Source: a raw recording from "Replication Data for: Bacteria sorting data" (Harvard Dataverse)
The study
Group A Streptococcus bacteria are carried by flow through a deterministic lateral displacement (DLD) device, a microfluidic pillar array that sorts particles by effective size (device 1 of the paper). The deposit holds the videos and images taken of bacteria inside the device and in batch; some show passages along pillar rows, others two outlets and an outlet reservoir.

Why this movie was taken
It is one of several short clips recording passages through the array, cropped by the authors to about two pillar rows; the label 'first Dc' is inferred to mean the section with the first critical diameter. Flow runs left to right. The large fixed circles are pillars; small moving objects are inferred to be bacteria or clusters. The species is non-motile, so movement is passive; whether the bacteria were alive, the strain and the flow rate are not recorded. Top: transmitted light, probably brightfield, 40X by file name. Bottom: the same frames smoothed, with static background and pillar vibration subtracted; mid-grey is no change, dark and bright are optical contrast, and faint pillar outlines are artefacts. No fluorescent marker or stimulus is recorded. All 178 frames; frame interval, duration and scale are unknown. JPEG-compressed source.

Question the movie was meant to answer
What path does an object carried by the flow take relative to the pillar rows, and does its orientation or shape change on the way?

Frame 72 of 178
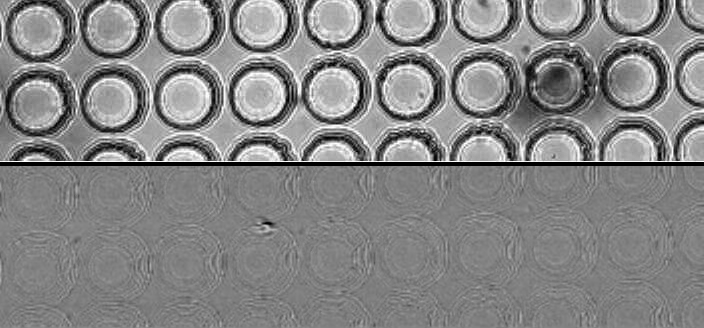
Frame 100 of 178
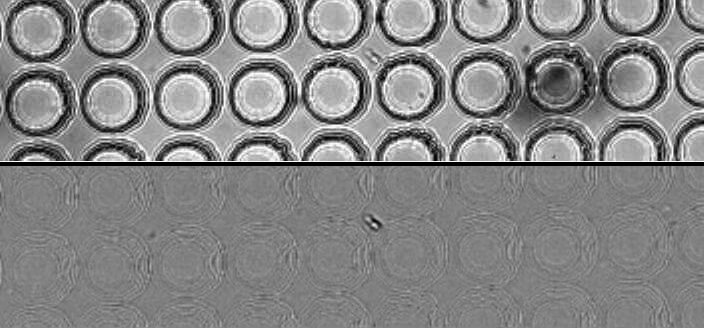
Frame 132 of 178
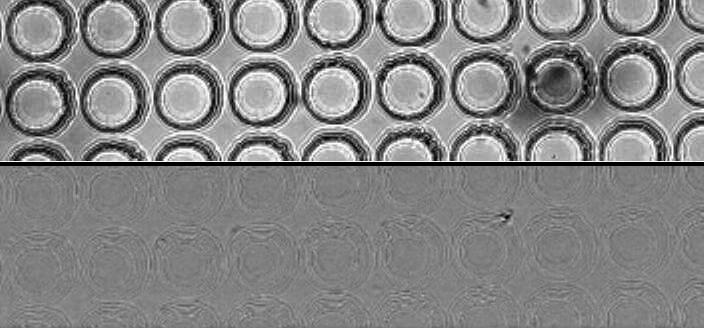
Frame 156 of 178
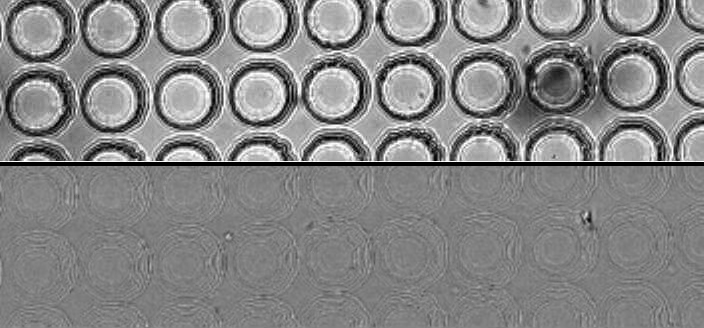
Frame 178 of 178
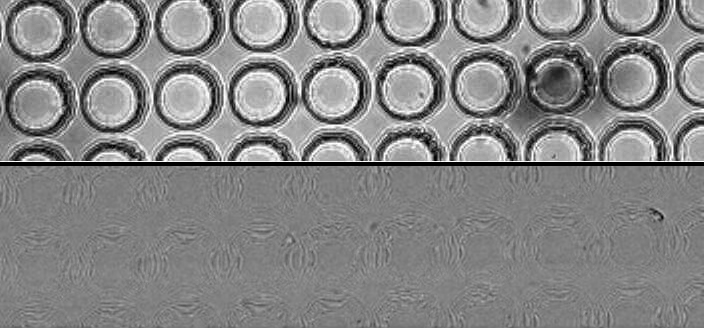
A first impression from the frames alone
A small trailing speck sinks into the pillar recess and may be starting a zigzag step as the clip ends. Seen: at the same phase between pillars, this speck lies roughly 9% of a pillar spacing below the main unit's track before pillar four (about frame 152). After pillar four (frame 178) it lies roughly 20% below, clearly under the level of the crests. These are rough contact-sheet readings. Known: an object below the critical diameter should sink pillar by pillar and then cross the row. Inference: if it is a single coccus or pair, this row may be carrying a bumped unit and a zigzagging one in the same clip. The notes said only that it had not crossed. It is hard to see over the crest (about frames 167-172), so continuity there is assumed.

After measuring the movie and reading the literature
Trailing speck dips deeply, then climbs back
A small speck carried along a row of pillars is not sinking step by step: its depth goes up and down from pillar to pillar, and it had already climbed back over a pillar from a deeper dip than the one seen when the clip ends.

The test that would settle the question cannot be run: the clip ends at frame 178, so whether the speck clears pillar five is unseen.

The first reader saw a small speck far behind the main bacterial unit, found it lower in the recess after pillar four than in the one before, and suggested it was sinking pillar by pillar towards a zigzag step. The readings are right. With background and pillar shake removed from the raw panel and pillar centres fitted, the speck is 9.4% of a pillar spacing below the main unit's track before pillar four and about 20% below at the end. It is one object, visible in every frame over pillar four.

The interpretation fails on the speck's earlier history. It enters at about frame 62. Its lowest heights in five successive gaps are 20.6, 26.0, 14.7, 25.2 and 19.4 pixels. The third dip is deeper than the last, and from it the speck climbed over pillar three, visible frame by frame and recovered by an automatic linker. The same rise and fall appears with four background treatments and in the supplied panel, so processing did not make it. Cropping only hides what follows. Depth in a recess does not announce a crossing here.

Among tracks of five or more gaps, 11 of 13 falls over 3 pixels were followed by a higher next gap (adding a lower-lane object). Regression to the mean contributes, and that lower-lane object really does descend steadily. No crossing was seen in 38 track segments from four movies, but the linker kept only 7 of 10 synthetic crossings. With a tilt of 0.041 a zigzagging object would cross about once in 24 pillars (inference), so four crests cannot settle the long-run mode.

A small speck in one of three other clips dips alternately deep and shallow over eight gaps. A two-pillar rhythm is weakly supported: p=0.026 there and 0.10 here, with only 2 of 14 tracks under 0.05, uncorrected.

The cause is untested. Turning of a cell pair or chain is plausible, but orientation was not resolved. Diffusion or depth changes remain open. Neighbouring specks are an unlikely cause: one was near in 2 of 18 frames at the deepest gap and 3 of 7 at a shallow one.

The nearest paper opened, PMC5052630, already describes tumbling objects with changing effective radius and irregular lane swaps. The source paper was not accessible. What remains is an accurate reading of two positions, wrongly extrapolated.

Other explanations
1. Zigzag step starting at f178. For: last dip is 5-6 px deeper than the one before and is cut off, so it could deepen. Against: recovery from a deeper dip at gap 2-3. Four crests cannot decide the long-run mode, since a tilt of 0.041 implies about one crossing per 24 pillars (inference). About 0.1 for crossing at pillar 5.
2. Different objects at f152 and f178. Against: followed in every frame. Under 0.03.
3. Background, vibration or projection artefact. Against: same dips with five treatments, two panels. No temporal averaging or projection was used; cropping only hides the outcome. Under 0.02.
4. Change of depth in the channel, or diffusion. For: objects differ in focus contrast. Untestable without z, scale or frame rate. About 0.35.
5. Interaction with faint neighbours seen ahead at f103-114 and f173-178. Counted: neighbour within 8-35 px in 1/8, 3/7, 2/18, 2/8 and 3/7 frames of gaps one to five. The deepest gap has 2/18 and a shallow gap 3/7, so no relation to depth. About 0.05.
6. Fixed defect at one gap. Against: the main unit (32.4) and dark speck (29.7) show no deep dip at gap 2-3. Under 0.05.

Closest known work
Nearest, PMC5052630 (passages opened). Same: tumbling non-spherical objects in DLD have a constantly changing effective radius, and lane swaps come at irregular intervals. Differs: red cells, lane swaps counted, not dip depth.
PMC13118485 (passages opened). Same: diffusion makes the zigzag/displacement transition gradual; shape makes motion hard to predict; cites bacterial cluster sorting (its ref. 26, not opened). Differs: microspheres, outlet counts.
PMC7559514 (passages opened). Same: diffusion combined with deterministic DLD motion. Differs: model, no bacterial tracks.
PMC8951003 (passages opened). Same: bacteria in DLD, bump and zigzag modes, critical-diameter formula. Differs: rods and minicells, scored at outlets.
PMC9611947 (passages opened; a review). Same: rotation of non-spherical particles in DLD. Differs: no bacterial tracks of this kind.
Left as new: only the per-gap depth record of one small bacterial speck, with one similar speck in another clip.

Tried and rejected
Orientation of the speck: incoherent in three of four gaps. Orientation of large units in the other clips: no clear link with dip depth. Neighbour interaction: no relation to depth. Positive control for descent: a lower-lane object of this clip goes steadily from -27.5 to -39.1 px relative to the middle row over seven gaps, so steady descent is detectable, and at least one object does descend across a lane. Positive control for crossing: 7 of 10 synthetic crossings were kept as one track, so absence of crossings is only moderately secure.

